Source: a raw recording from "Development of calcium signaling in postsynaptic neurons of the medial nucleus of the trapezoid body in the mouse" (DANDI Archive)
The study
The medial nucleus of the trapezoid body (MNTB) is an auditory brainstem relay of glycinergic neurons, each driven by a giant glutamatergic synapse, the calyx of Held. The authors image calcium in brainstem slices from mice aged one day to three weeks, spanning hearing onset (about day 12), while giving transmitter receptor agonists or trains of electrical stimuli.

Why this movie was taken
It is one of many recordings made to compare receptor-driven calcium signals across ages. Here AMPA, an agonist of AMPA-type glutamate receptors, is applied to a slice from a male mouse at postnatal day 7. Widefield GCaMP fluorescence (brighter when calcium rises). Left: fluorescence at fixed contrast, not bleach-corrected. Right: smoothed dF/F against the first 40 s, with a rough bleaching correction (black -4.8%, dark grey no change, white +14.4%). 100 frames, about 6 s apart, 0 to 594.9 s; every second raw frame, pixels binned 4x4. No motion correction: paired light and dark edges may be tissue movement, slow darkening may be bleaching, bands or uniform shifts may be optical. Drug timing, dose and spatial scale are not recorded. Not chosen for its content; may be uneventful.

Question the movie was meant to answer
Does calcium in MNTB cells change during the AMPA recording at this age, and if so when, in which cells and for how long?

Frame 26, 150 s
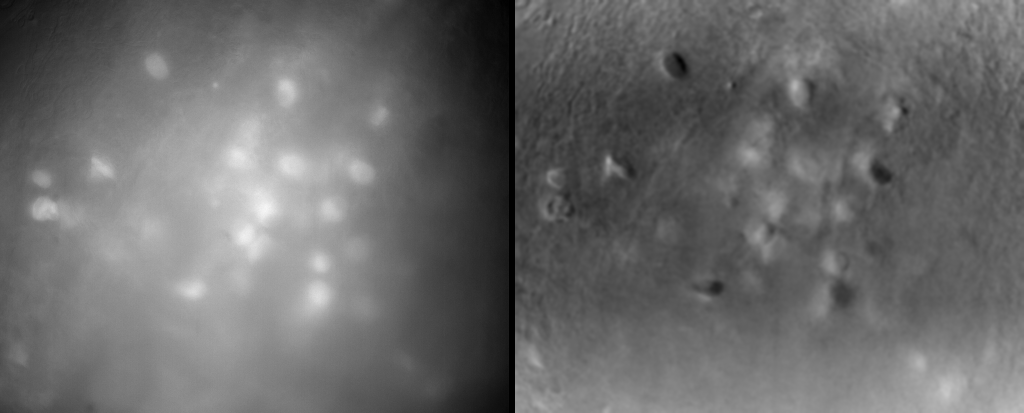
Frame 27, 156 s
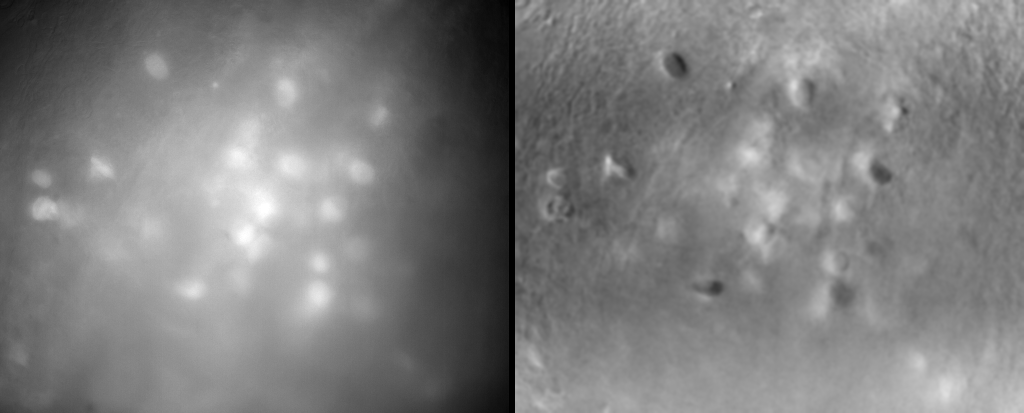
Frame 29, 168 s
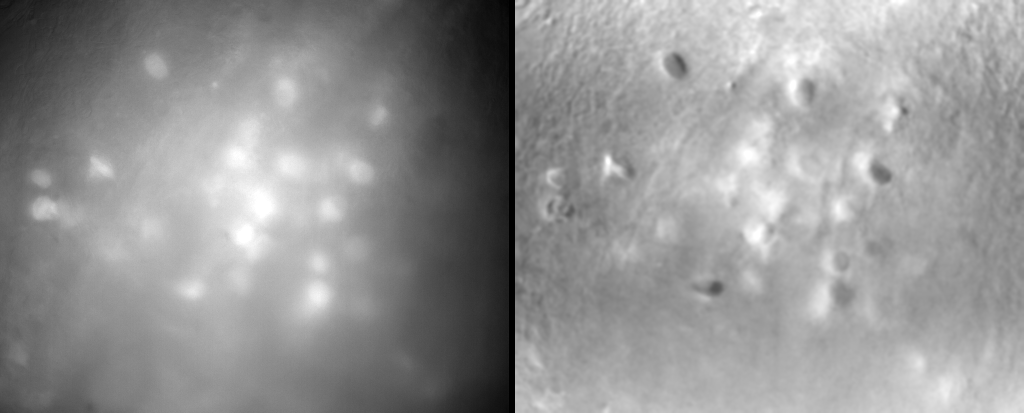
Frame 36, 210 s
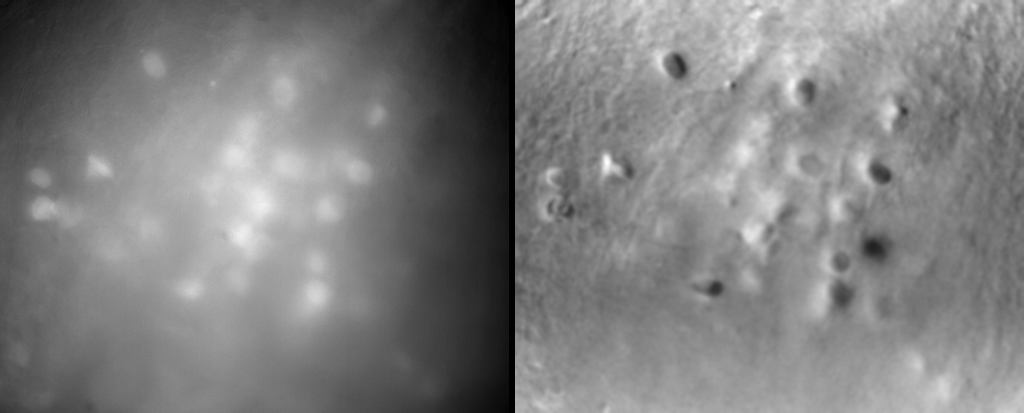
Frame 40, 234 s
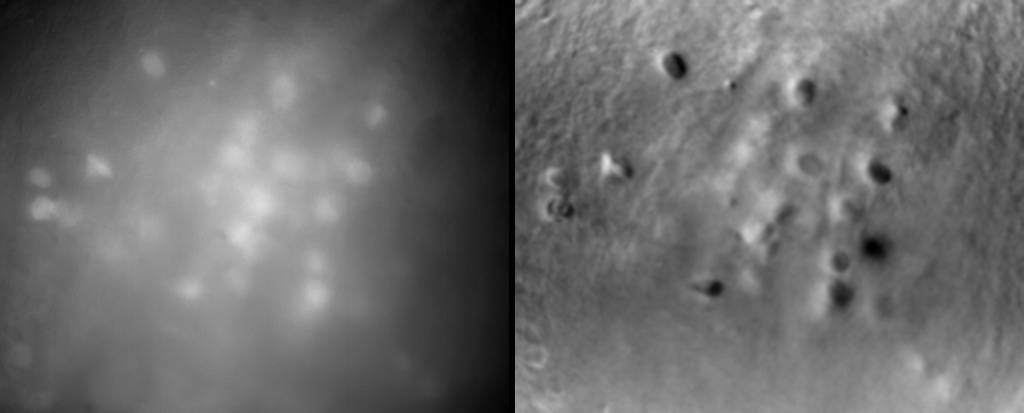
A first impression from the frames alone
One soma abruptly and permanently loses its GCaMP signal just after the response peak. Frames: this soma darkens from about 180 s, loses half its contrast in about 10 s and merges with the haze by 210 s. There is no matching bright edge, its neighbours stay put and it never returns by 595 s. Established: a cytosolic indicator leaks out when the membrane ruptures, and calcium clearance would leave a resting cell outline. Inference: membrane failure and loss of GCaMP. The onset follows the total-signal peak (168-174 s) by only about 10 s. Earlier notes argued against AMPA overload because the cell showed no rise, but a calcium-loaded cell with saturated GCaMP could not show one. An AMPA-triggered death is therefore possible but unproven. A fall from high resting calcium or the cell leaving focus is less likely but not excluded.

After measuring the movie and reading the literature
Two AMPA-unresponsive neurons abruptly lose their glow
In one brain slice from a week-old mouse, 2 of 18 tracked nerve cells, neither of which brightened relative to its surroundings under the drug AMPA, each abruptly lost the glow of their calcium sensor for the rest of the recording, nearly three minutes apart; leakage from dying cells is the likeliest cause but was not tested.

Untested first: these files hold no death dye, no tdTomato channel, no z-stack and no agonist-free control. That cells died, and why, is inference.

What is seen: AMPA reaches this slice at about 144-150 s and several somata brighten relative to their surroundings. The first reader's soma does not: its excess signal changes by -4% at peak while five others rise 33-55%, and by -8 to -11% on average with three ring choices. At 179 s it vanishes. Contrast falls from 4.1% to 0.1% over frames 31-36 with a time constant of 12.5 s and never returns. Artificial blur to the same amplitude widens it to 17.4 px; the real cell stays at 13.5 px and loses more light. It therefore fades in place, although it had been dimming and widening slightly beforehand.

It is not alone. A brighter soma does the same at 347 s (time constant 11 s), also without a relative AMPA rise. For that cell the blur control is weak, so defocus is less firmly excluded. In total 2 of 18 cells in this movie vanished, against 0 of 116 in five other movies, where the detector recovered 99-100% of injected losses. One of those movies moves and refocuses.

The likeliest reading, about 70%, is that two already injured neurons lost membrane integrity and leaked GCaMP. Unresponsive GCaMP-filled neurons associated with dead cells are known in neonatal acute slices (PMC11232372), and disappearing fluorescent protein is an accepted death readout (PMC12034461). Against this, 6 of 8 unresponsive cells here and 72 of 72 elsewhere did not vanish, the target is dim rather than visibly filled, and no leak halo was seen. Calcium falling to rest in an intact cell remains possible, about 17%.

The proposed AMPA link is not supported. The second event comes about 175 s after the response peak; 0 of 10 responders here and 0 of 103 cells in four other AMPA movies were lost. This recording also faded most, 33% against about 7-19%, so light or slicing damage is at least as good a cause, though that fade includes whole-field steps.

The source paper does not describe this in the text I read, and the 11 cells in its AMPA table all rise. What is left as new is small: the time course of indicator loss in two MNTB somata from one slice. Its practical value is a caution, since such a cell would look like a falling calcium trace. The deciding test is to image the co-expressed tdTomato with and without AMPA.

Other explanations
Causes of death, if it was death (sub-cases of the 70%):
1. AMPA-triggered excitotoxic rupture, about 15%. Needed tests: an agonist-free control, and loss in responding cells. The first cannot be run; the second came out against it: 0 of 10 responders in this movie, 0 of 103 cells in four other AMPA movies. The target's onset is about 10 s after the field peak, but the second soma's is about 175 s after. 2/18 versus 0/103 gives p=0.02, but cells cluster by slice.
2. Slicing injury or light damage unrelated to AMPA, about 55%. This movie's field mean fell 33% against about 7-19% in the others, but part of that is late whole-field steps, so it is not a light dose. The two causes cannot be separated.

Not death:
3. Calcium dropping from a stuck-high level to rest, cell intact, about 17%. For: GCaMP6f is dim without calcium and 12 s is a plausible clearance time. Against: no resting outline in the target, no recovery. Needs the red channel.
4. Focus change or movement, about 7%. Target: the blur control is against it. Second soma: the control is weak. Rest-of-field sharpness and drift are smooth.
5. Intracellular quenching (e.g. acidification) without rupture, about 4%. Untestable here.
6. Bleaching or optical artefact, about 2%. One cell at a time and abrupt.

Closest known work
PMC11232372 (opened), nearest. Same: neonatal acute slices, unresponsive GCaMP-filled neurons associated with propidium-positive death. Differs: neocortex, two-photon, counts by depth and incubation time; in the passages read, no single soma losing GCaMP in real time and no AMPA in MNTB.

PMC12034461 (opened). Same: loss of neuronal fluorescent protein scored as death ('fluorophore quenching assay'). Differs: hypoxia-ischaemia, mostly calcium-insensitive mRuby, followed over days.

PMC5520892 (abstract only). Same: neonatal brainstem slice excitotoxicity with calcium transients. Differs: hypoglossal motoneurons, uptake block, counts after 4 h.

PMC13679670 (opened): source of the recordings, does not report it.

Left as new: only the time course of loss (about 11-12 s) in two MNTB somata.

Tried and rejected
- Lateral shift as cause: rejected.
- Defocus: rejected for the target by a blur control; the same control is weak for the second soma.
- Leak halo or flash: none found; at 6 s sampling in widefield a diluted leak would probably be invisible.
- Uniqueness: rejected, a second soma found.
- 'Bright' as a shared feature: dropped. The second soma is bright (13.6% contrast) but the target is among the dimmest (5.9%) of 12 hand-tracked cells.
- Unresponsiveness as predictor of loss: not established. 2/8 versus 0/10 in this movie, p=0.18; across all six movies 2/80 versus 0/54, p=0.52. Unresponsive cells here versus elsewhere, 2/8 versus 0/72, p=0.009, points to something about this slice, but cells in a slice are not independent. The 10% cut-off is mine, and out-of-focus cells can look unresponsive.
- Candidate at x224, y114 in the second movie: slow fade during about 10 px of drift and refocusing; not counted.
- Projection or excerpting: single-plane frames, no z-projection or time averaging. Taking every second frame and 4x4 binning cannot create a one-cell fade over about 5 frames that stays gone; they could hide a brief flash or a small leak. The dF/F panel's bleaching correction cannot be the source because the fade is measured in the uncorrected left panel. Clipping at white affects at most 0.2% of pixels per frame.
- Literature searches gave no closer match.

